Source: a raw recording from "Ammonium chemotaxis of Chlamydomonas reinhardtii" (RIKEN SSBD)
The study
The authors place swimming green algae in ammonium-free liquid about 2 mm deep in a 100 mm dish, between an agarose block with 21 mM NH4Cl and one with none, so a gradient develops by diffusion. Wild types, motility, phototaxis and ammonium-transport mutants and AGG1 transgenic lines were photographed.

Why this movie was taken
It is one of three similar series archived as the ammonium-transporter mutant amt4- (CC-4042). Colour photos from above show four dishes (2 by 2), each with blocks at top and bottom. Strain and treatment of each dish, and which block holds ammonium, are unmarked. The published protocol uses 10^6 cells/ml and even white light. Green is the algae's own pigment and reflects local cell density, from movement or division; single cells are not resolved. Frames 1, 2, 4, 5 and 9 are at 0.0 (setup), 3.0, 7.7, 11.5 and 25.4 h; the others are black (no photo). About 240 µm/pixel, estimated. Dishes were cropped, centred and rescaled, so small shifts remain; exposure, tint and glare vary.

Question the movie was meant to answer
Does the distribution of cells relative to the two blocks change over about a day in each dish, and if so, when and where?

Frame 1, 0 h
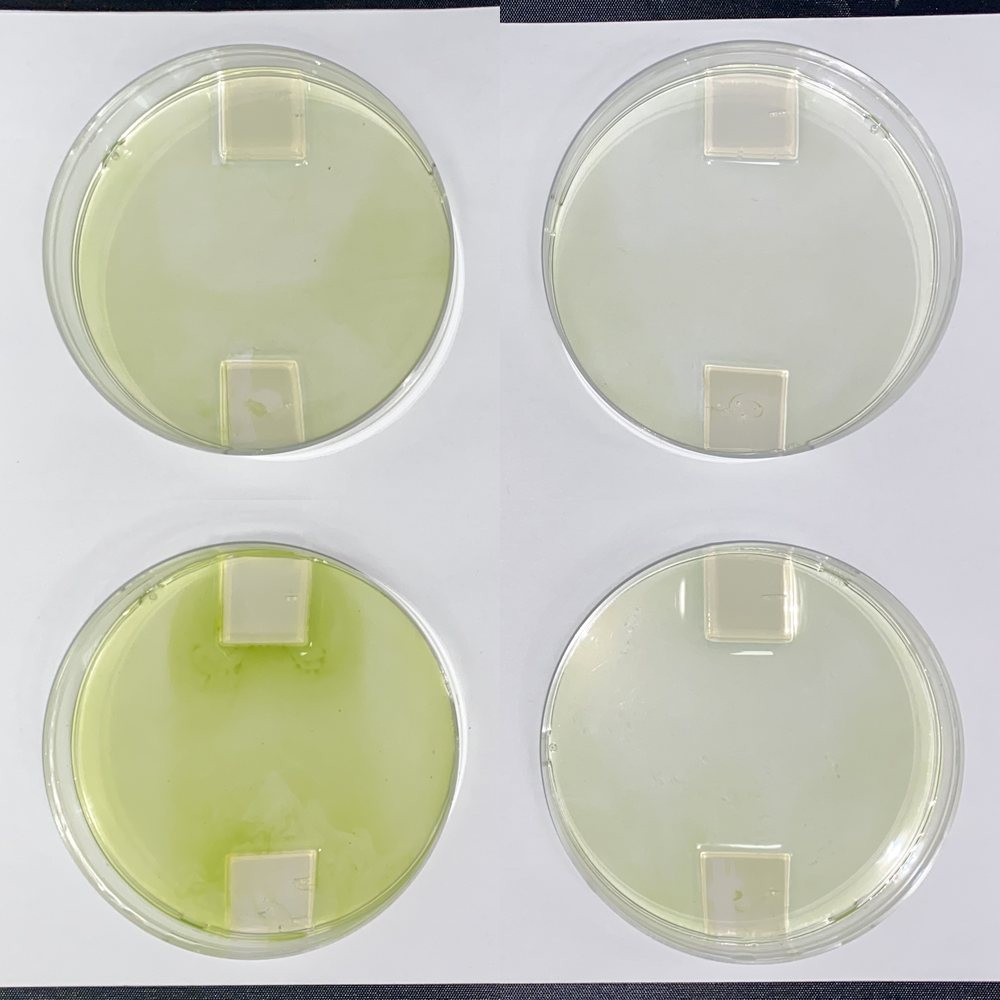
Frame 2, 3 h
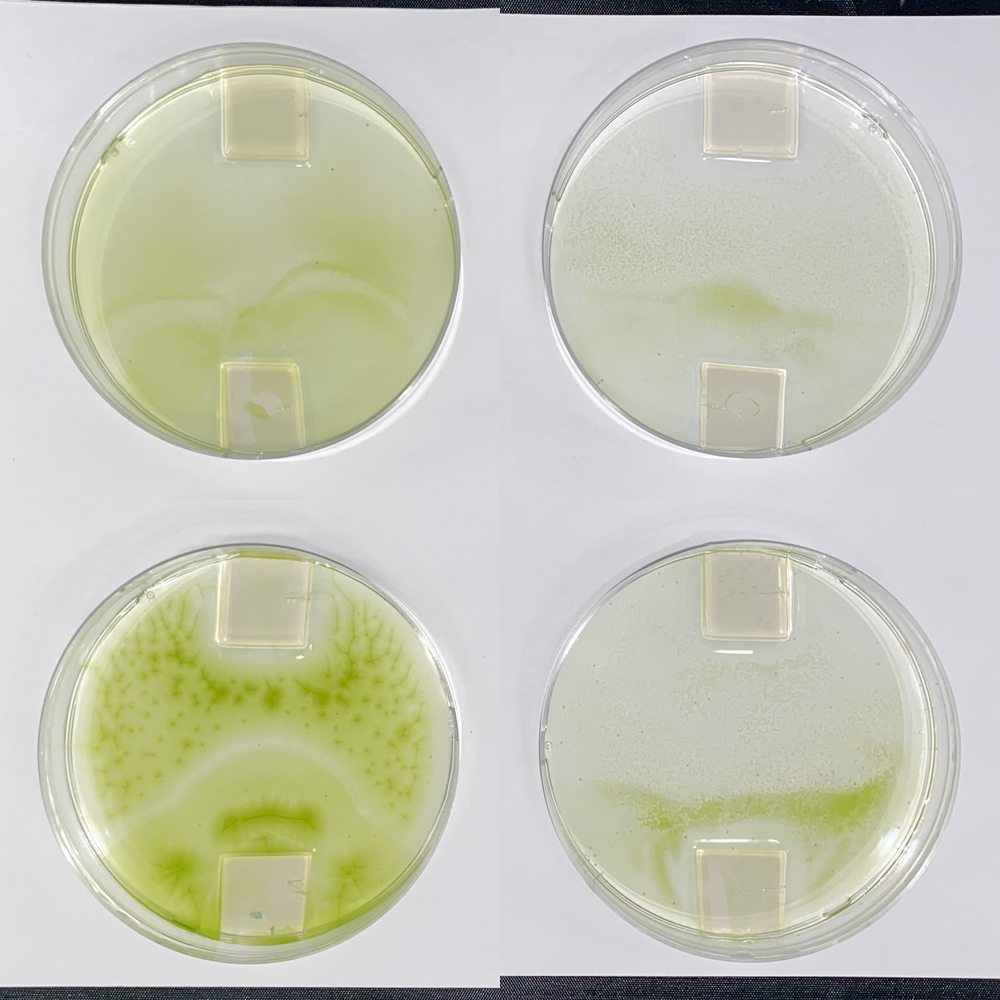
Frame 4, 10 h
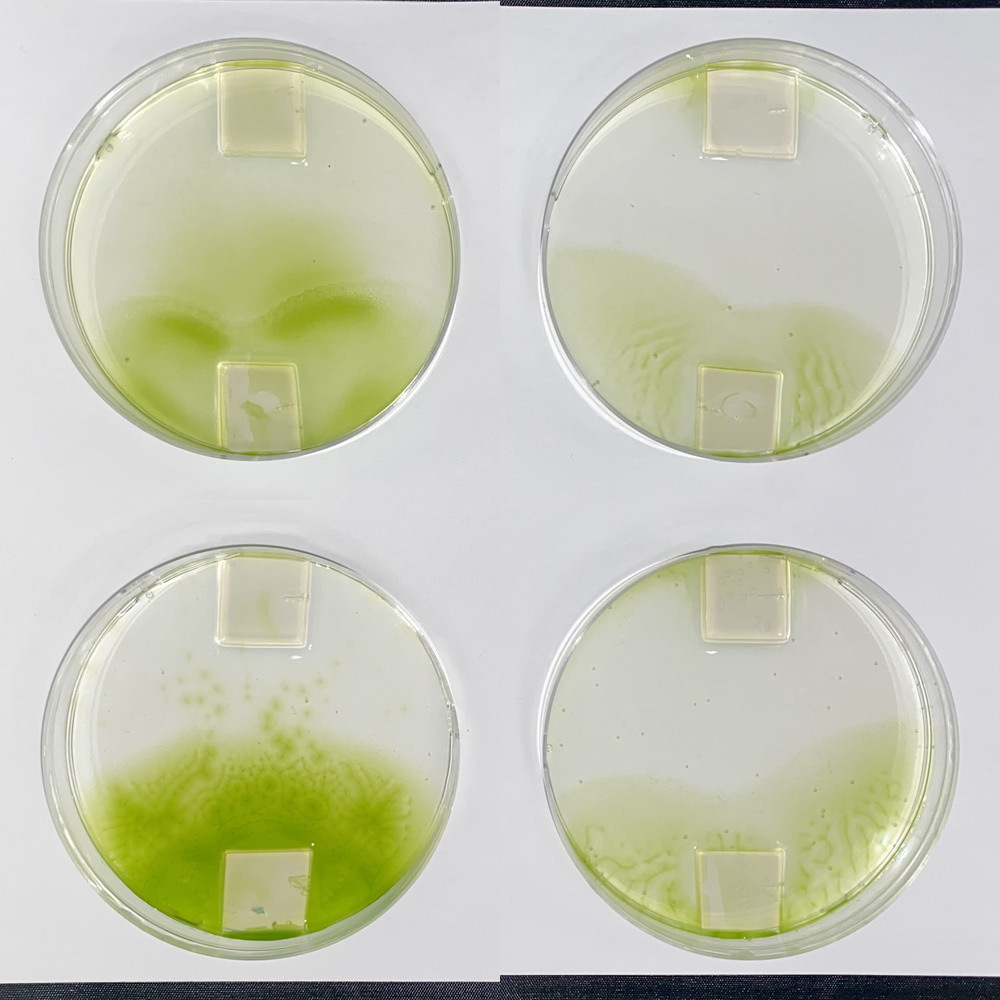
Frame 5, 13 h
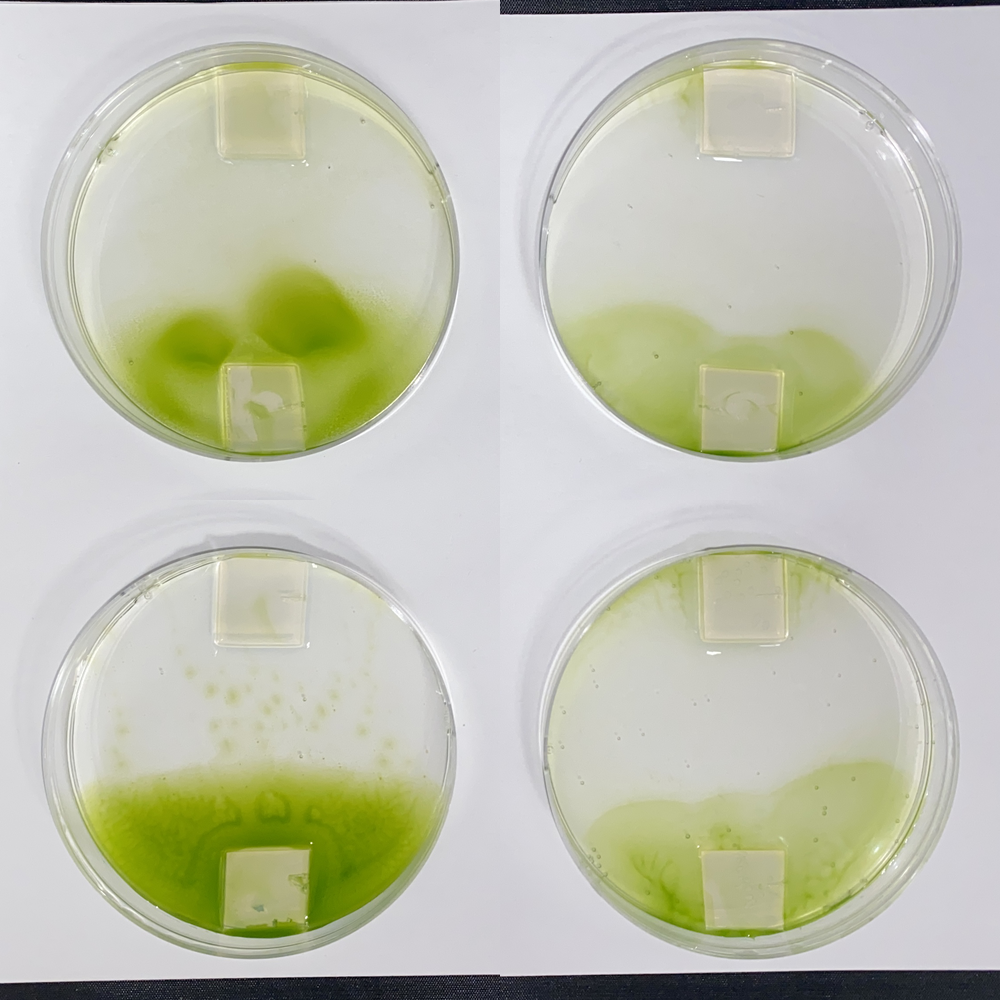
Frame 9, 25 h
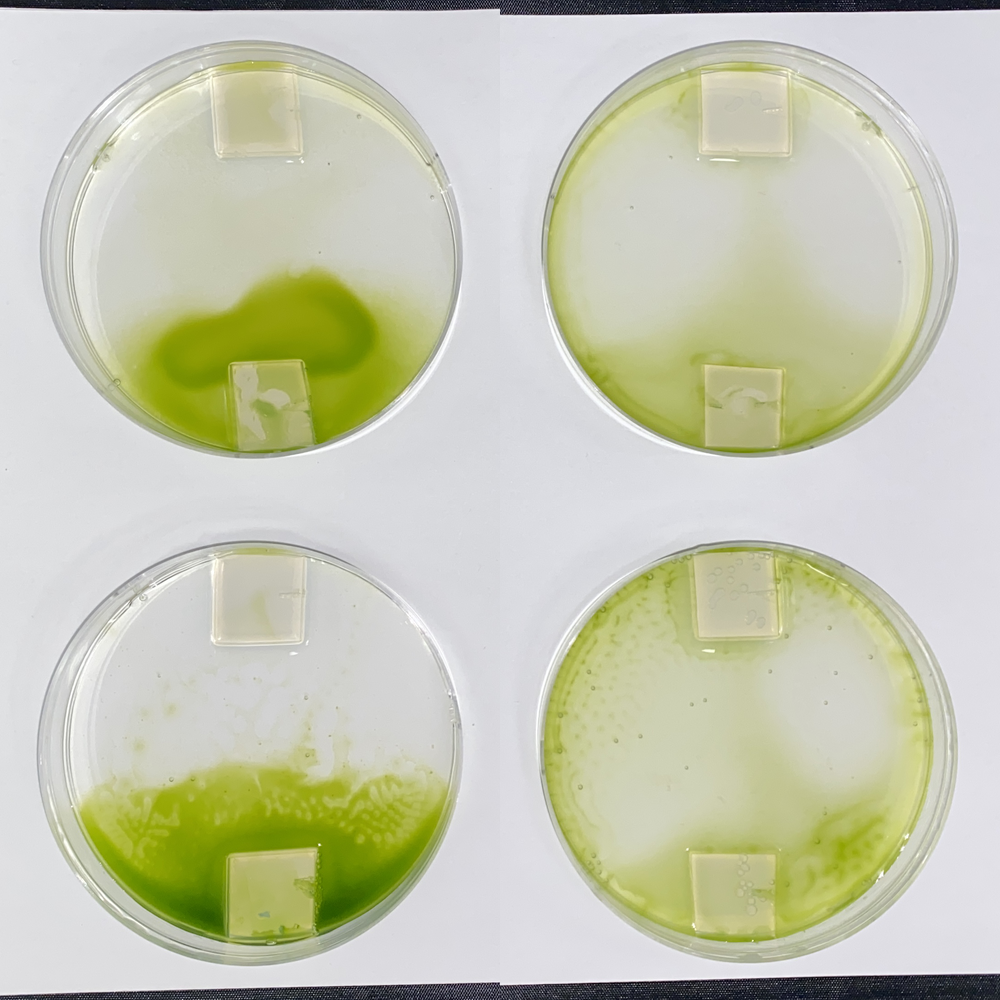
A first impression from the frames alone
A sharp depleted arc separates a smooth inner layer from a plume-filled outer layer, farther out than diffusion should carry a strong cue. Seen: at 3 h a narrow pale arc curves round the lower block. Cells outside it form dots and branching threads, while those inside form a smooth layer apart from the band near the block and two star-shaped clusters beside it. Paler arches also occur in the upper-left dish. Established: diffusion moves ammonium only about a centimetre in 3 h. Inference: the arc could mark the leading edge of a thin, slightly dense salty layer spreading along the floor. Such a layer would carry ammonium quickly and, by stabilising the water column, suppress sinking plumes behind its front. This one mechanism would link the arc's position, its sharpness and the change of pattern across it. Extreme sensitivity to trace ammonium, with inward recruitment, is the alternative.

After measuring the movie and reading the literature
Pale ring parts two patterns of swimming algae
In one of twelve dishes photographed about three hours after agarose blocks were added, a thin pale ring about 26 mm from one block separated smoothly spread algae from algae clumped into dots and threads, but what emptied the ring, and whether ammonium had reached it by diffusion or by flow, is not shown.

In one of twelve dishes photographed about three hours after blocks were added, swimming Chlamydomonas show a thin pale arc round the lower block. No later or earlier photo shows how it formed, no ammonium or flow was measured, and the dishes are unlabelled, so its cause is untested.

The arc itself is real. It lies 25-27 mm from the block front, is about 4 mm wide and 39% paler than either side, against 8% for the same search at setup. All three raw colour channels show it. Outside it are dots and threads; the zone just inside is smoother, though a dense band and two star clusters lie near the block. One other dish has a weaker pale arch without plumes.

The proposed cause was a dense salty layer that both carries ammonium quickly and stops plumes. The first half is plausible. A model shows that such a layer can flow, raising ammonium at 26 mm from 0.6 µM to 4-32 µM, and the source paper fitted a dye coefficient 32 times the published one while setting fluid velocity to zero. Yet diffusion alone already brings nearly 1 µM, and I found no detection threshold. The second half fares poorly: the modelled vertical salt difference near the arc is at most 0.03 mM, against roughly 0.8 mM needed, and another dish has plumes inside its front and smooth liquid outside.

My preferred reading, held at about 40%, is a parting line: inside, algae respond to the block; outside, they gather into plumes. In the inner zone green shifts toward the block. But the test for capture across the arc came out weakly against it. The arc zone's share of green fell from 11.4 to 7.0%, the whole inner zone rose only from 30.8 to 31.8%, and a zone farther out gained more. These shares are rough, because greenness is not calibrated between photos, but outward loss is as good a fit. Nor do fronts elsewhere agree: 2 of 4 contract toward the block, the other 2 do not, one drifting outward; a fifth dish forms a sharp line at 32 mm only at 11.7 h.

The nearest paper, PMC10319813, describes mid-dish gathering and later migration in this assay. What is left is an arc and texture contrast in a single dish, not described in the text I read; the supplementary figure of these dishes could not be seen. Photos every few minutes, with a map of ammonium and dye and density-matched blocks, would show whether the arc spreads outward or opens in place, and which way the algae leave it.

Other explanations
1. The reader's single mechanism (dense salty layer whose edge sets the arc and stops plumes): about 15%.
For: the layer is able to flow; the model moves the 0.1 mM contour at 3 h from 16.5 to 19.5-23.5 mm. The source paper fitted 1.42e-4 cm2/s to dye against a published 4.4e-6. Some fronts are lobed. A late line at 32 mm in 1 dish and outward drift in another suit a spreading edge.
Against: modelled top-bottom salt difference just inside the arc is 0.0003-0.03 mM against about 0.8 mM needed (assumed cell size and density), though about 0.5 mM is possible within 5-10 mm. Other2 lower-left has plumes inside its front (0.074-0.091) and smooth liquid outside (0.016-0.018) at 5.6 h. Plumes fill the inner zone of the main dish by 7.7 h. Main upper-left has arches without plumes. 2 of 4 fronts contract.

2. Outward withdrawal: plumes outside draw cells from the strip. About 20%. The share of green at 36-48 mm rose 5.6 points and the inner share hardly changed. Against: that gain may come from the cleared halo round the upper block, and main upper-left has pale arches without plumes.

3. A flow or handling boundary from block placement, or an early pulse of liquid from the wet block: about 15-20%. Swirls are visible at 0 h. Not testable here.

4. Flow brings the cue farther than diffusion but does not itself suppress plumes: about 30%. This concerns delivery and can accompany the parting line; it is not exclusive.

5. Photographic or processing artefact: under 3%.

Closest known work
Nearest: PMC10319813 (opened), the same assay and data. Same: cells gather near mid-dish at about 3 h and then move to the source; dye spreads faster than its published diffusion. Left as new: one dish with a pale arc and a plume/smooth contrast across it, not described in the text I read; its cause is untested.

PMC11621555 (opened by keyword): same group's lane assay, fitted dye coefficient 7.5e-5 cm2/s, again above 4.4e-6 though called in concurrence. No dish patterns.

PMC12806025 (opened by keyword): bioconvection plume lattice in B. subtilis. Same kind of dense dots in a shallow layer; no solute source or arc in the passages read.

Search abstracts only, not opened: PMC4844308, PMC4823988, PMC13014229; none mentions such an arc.

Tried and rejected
- I first argued that the fronts contract inward. Refitted with fixed block edges, only 2 of 4 do; the claim is narrowed.
- Mass balance in the main dish, run to test inward capture, did not support a net gain across the arc.
- The earlier statement that about two thirds of the arc's green was lost is dropped: S is not calibrated between photos (total S rose 66%).
- The automatic front finder picked the inner band in the target dish; it is also unreliable in pale or multi-ridged dishes such as other2 lower-left after 3 h and other3 lower-right before 11.7 h.
- A fixed 21 mM boundary model gave 0.1 mM fronts at 45-48 mm; rejected because the block holds only 0.8 ml. The finite-block model is depth-averaged and crude near the block.
- A check's trough results were cut off; rerun in a check.
- Searches for salt stratification suppressing algal plumes, convection in chemotaxis assays, an ammonium threshold and a depleted moat found no direct precedent.

